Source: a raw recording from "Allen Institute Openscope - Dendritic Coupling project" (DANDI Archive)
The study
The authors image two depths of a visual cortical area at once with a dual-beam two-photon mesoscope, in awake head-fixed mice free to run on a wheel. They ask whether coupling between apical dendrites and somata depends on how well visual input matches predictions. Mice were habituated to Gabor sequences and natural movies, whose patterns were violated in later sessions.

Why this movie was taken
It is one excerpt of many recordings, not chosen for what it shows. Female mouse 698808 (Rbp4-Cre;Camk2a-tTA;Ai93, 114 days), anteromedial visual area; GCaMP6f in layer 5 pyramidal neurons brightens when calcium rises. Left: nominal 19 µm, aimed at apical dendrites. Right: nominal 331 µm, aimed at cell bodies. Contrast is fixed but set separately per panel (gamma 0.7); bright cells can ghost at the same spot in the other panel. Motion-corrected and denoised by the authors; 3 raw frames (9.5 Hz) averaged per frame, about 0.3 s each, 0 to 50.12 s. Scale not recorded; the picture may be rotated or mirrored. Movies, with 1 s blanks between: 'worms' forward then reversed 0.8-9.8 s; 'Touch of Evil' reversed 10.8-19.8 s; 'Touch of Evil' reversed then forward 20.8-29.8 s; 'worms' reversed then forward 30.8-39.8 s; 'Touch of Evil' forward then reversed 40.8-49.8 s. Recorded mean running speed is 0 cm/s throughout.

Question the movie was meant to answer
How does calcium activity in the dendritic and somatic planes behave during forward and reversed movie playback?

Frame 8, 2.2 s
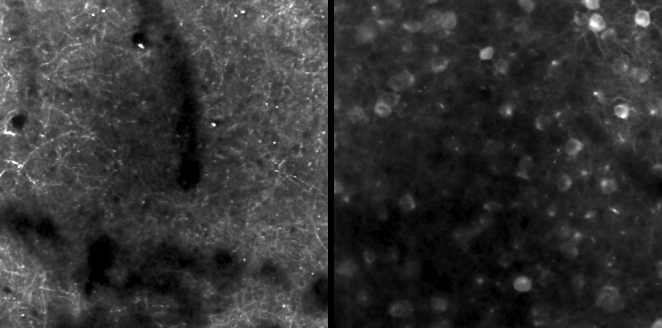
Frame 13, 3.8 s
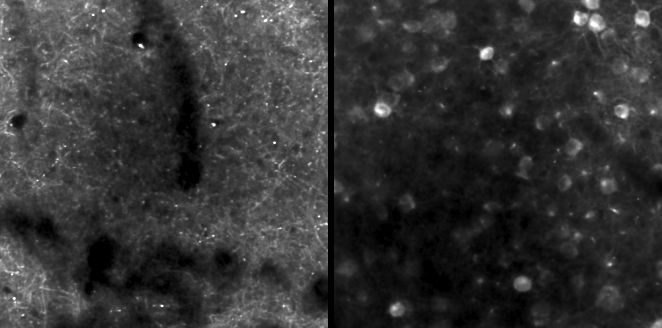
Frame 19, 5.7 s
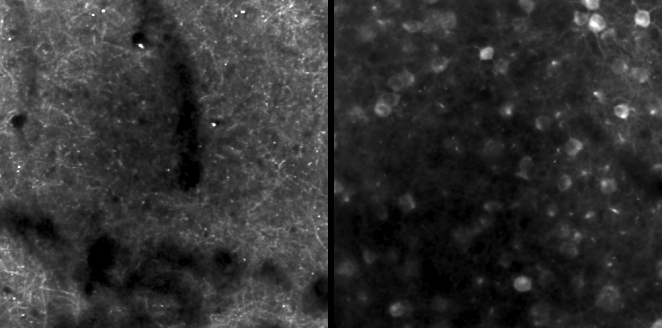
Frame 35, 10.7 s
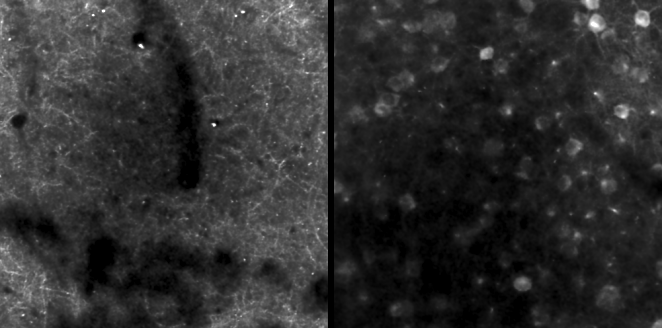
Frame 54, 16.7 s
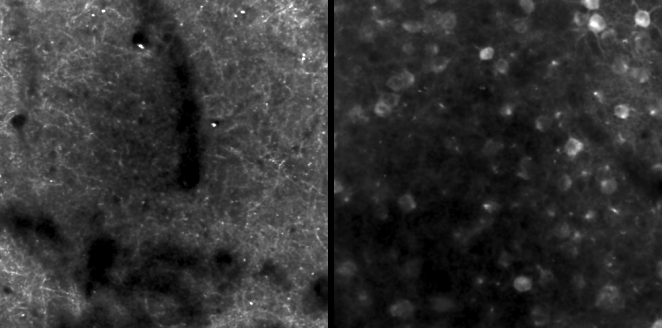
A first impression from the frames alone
The field-wide rise may recur at the same time within both forward passes of 'worms'. The notes treat the field-wide rises as unrelated to the stimulus, but two of the three line up. If the clip halves are equal, forward 'worms' runs 0.8-5.3 s and 35.3-39.8 s. The first rise spans about 2.2-5 s, or 1.4-4.2 s into forward play. The second spans about 36.6-39.4 s, or 1.3-4.1 s into forward play. Neither reversed pass (5.3-9.8 and 30.8-35.3 s) has a comparable sustained lift. Inference: a forward segment of a familiar clip may drive or permit a population-wide rise, while different individual cells join on each pass. Against this, there are only two passes, a third rise at 16.4-19.5 s falls in reversed 'Touch of Evil', similar swings occur elsewhere in the dataset, and denoising blurs onsets.

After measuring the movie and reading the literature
Two field-wide glows during one clip: chance unresolved
The whole field brightens by about one percent early in both of the two presumed forward showings of one film clip, but the second rise is short and inflated by one very active cell, and away from that cell a reversed showing rises more than it does, so a link to forward play is neither shown nor excluded.

The tests that would settle this cannot be run here: the session's remaining 'worms' repeats, the exact switch frames, pupil size and undenoised data are missing.

What is seen is that the diffuse glow of this layer 5 field rises early in 2 of 2 presumed forward halves of 'worms', by +2.56/+2.36 SD (dendritic/somatic plane) and +1.62/+1.42 SD. The changes are about 1% of raw counts, are not sideways drift, and are not a flat light leak, because brighter pixels change more.

The two rises are not one event repeated. The first is broad and peaks 3.5 s into the pass. The second peaks at 1.6 s, and after about a second the left of the field is back near the median. In the somatic plane it falls from +26.5 units near one saturated soma to +7.1 far away. Far from that soma it is +1.28/+0.80 SD, less than the reversed half at 30.8 s (+1.37/+2.02), and the chance probability weakens to 0.038/0.069. So the forward-reversed contrast inside this movie leans partly on one cell.

Other evidence favours the first reader. Lifts of at least 1 SD occur in 4 of 6 forward 'worms' passes in each plane over four movies and two mice, against 0 of 5 or 1 of 5 reversed passes and 1 of 26 or 0 of 26 tested starts of other clips. But two of the six are the passes that prompted the idea, and the threshold was chosen afterwards. Held-out passes give 2 of 4, with forward-minus-reversed p 0.081 and 0.153. The second mouse supplies one pass, +0.64/-0.49 SD. Similar rises occur in reversed 'Touch of Evil' and repeatedly in a Gabor recording, and local activity patterns do not match between the forward passes.

Could the data preparation have produced it? Not the first rise, as far as tested. For the second, the soma's ghost and branches brighten, and the soma dims, about 3 s before it fires, which I infer is denoiser pre-echo. With three frames averaged, onsets at 34-37 s are unreliable. Crosstalk makes the two planes one witness, not two. The 50 s excerpt leaves only two passes, and the record does not say whether both forward halves show the same frames.

My best guess, about even odds, is ongoing population fluctuation, a known property of visual cortex neuropil (PMC5519560), possibly tied to arousal in stillness (PMC5105162); that link is untested. A response to 'worms' in either direction keeps roughly a quarter of the weight, a forward-specific one about half of that. I found no paper on this dataset.

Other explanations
1) 'Worms' itself drives or permits a rise: about 28% in total, about half of it specific to forward play. For: counts above; F-F waveform r 0.81/0.84 (99/98th percentile); R map match F1-F2 rho 0.24, 99th percentile. Against: peaks at 3.5 vs 1.6 s; second mouse; the R map match falls to 0.12, 90th percentile, without the soma's surroundings, and L is 0.02; reversed 'worms' at 30.8 s rises more than F2 away from the soma. It also assumes a mid-clip switch (F2 lift ranges from -0.89 to +2.03 for switch times 33.8-36.3 s) and that both forward halves show the same frames; the record states neither.
2) Generic clip-on / blank-off drive: about 12%. For: the signal falls in all 4 blanks of this movie (L -0.71 to -2.55 SD), pooled drop p 0.028 L, 0.071 R. Against: pooled onset rise p 0.13/0.45; the signal rises in 3 of 4 blanks of rec_15985767; F2 follows no blank.
3) Instrument or processing as the whole cause: about 5%. Slopes scale with brightness and shifts are negligible. But halo and pre-echo shape F2, and crosstalk means the planes are not independent witnesses.
4) Pupil-linked arousal as the source: compatible with the best explanation, untestable here.

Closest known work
Nearest: PMC5519560 (opened). In mouse V1 L2/3, neuropil responds reliably to gratings and also has stimulus-independent modulations coherent over >=200 um. Same kind of signal, same ambiguity; differs in area, layer and stimulus. What would be left as new is only a lock to a film segment in AM layer 5, which is not established. PMC5105162 (opened): noradrenergic and cholinergic axon activity tracks rapid pupil changes in stillness, a plausible source; axons, not neuropil, no films. PMC8397750 (opened): V1 neurons fire in timed episodes in a repeated 'Touch of Evil' clip; single cells, V1. PMC6974354 (opened): L5 tuft-soma coupling is high regardless of vision or running; bears on the single-cell event in F2.

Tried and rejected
Screen light leak as a flat offset: rejected, slopes scale with brightness. XY drift: <=0.1 px. Denoising undershoot as the cause of F2: pre-echo seen, but the diffuse dip is only 1-3 units. Mirror symmetry: F1-R1 r 0.65/0.85 (84/96th percentile), F2-R2 and F1-R2 not notable in the global trace. Local pattern F1-R2 mirrored exceeds its null (0.155 L, 0.108 R); one of ten comparisons, planes share crosstalk, unexplained and not pursued. Soma searches in checks picked the wrong cell, corrected; the left-plane pattern test failed in a check and was rerun in a check. The other-clip control in a check omits mid-points of unswitched clips, including the one at 15.3 s with a +2.17/+2.45 SD lift.

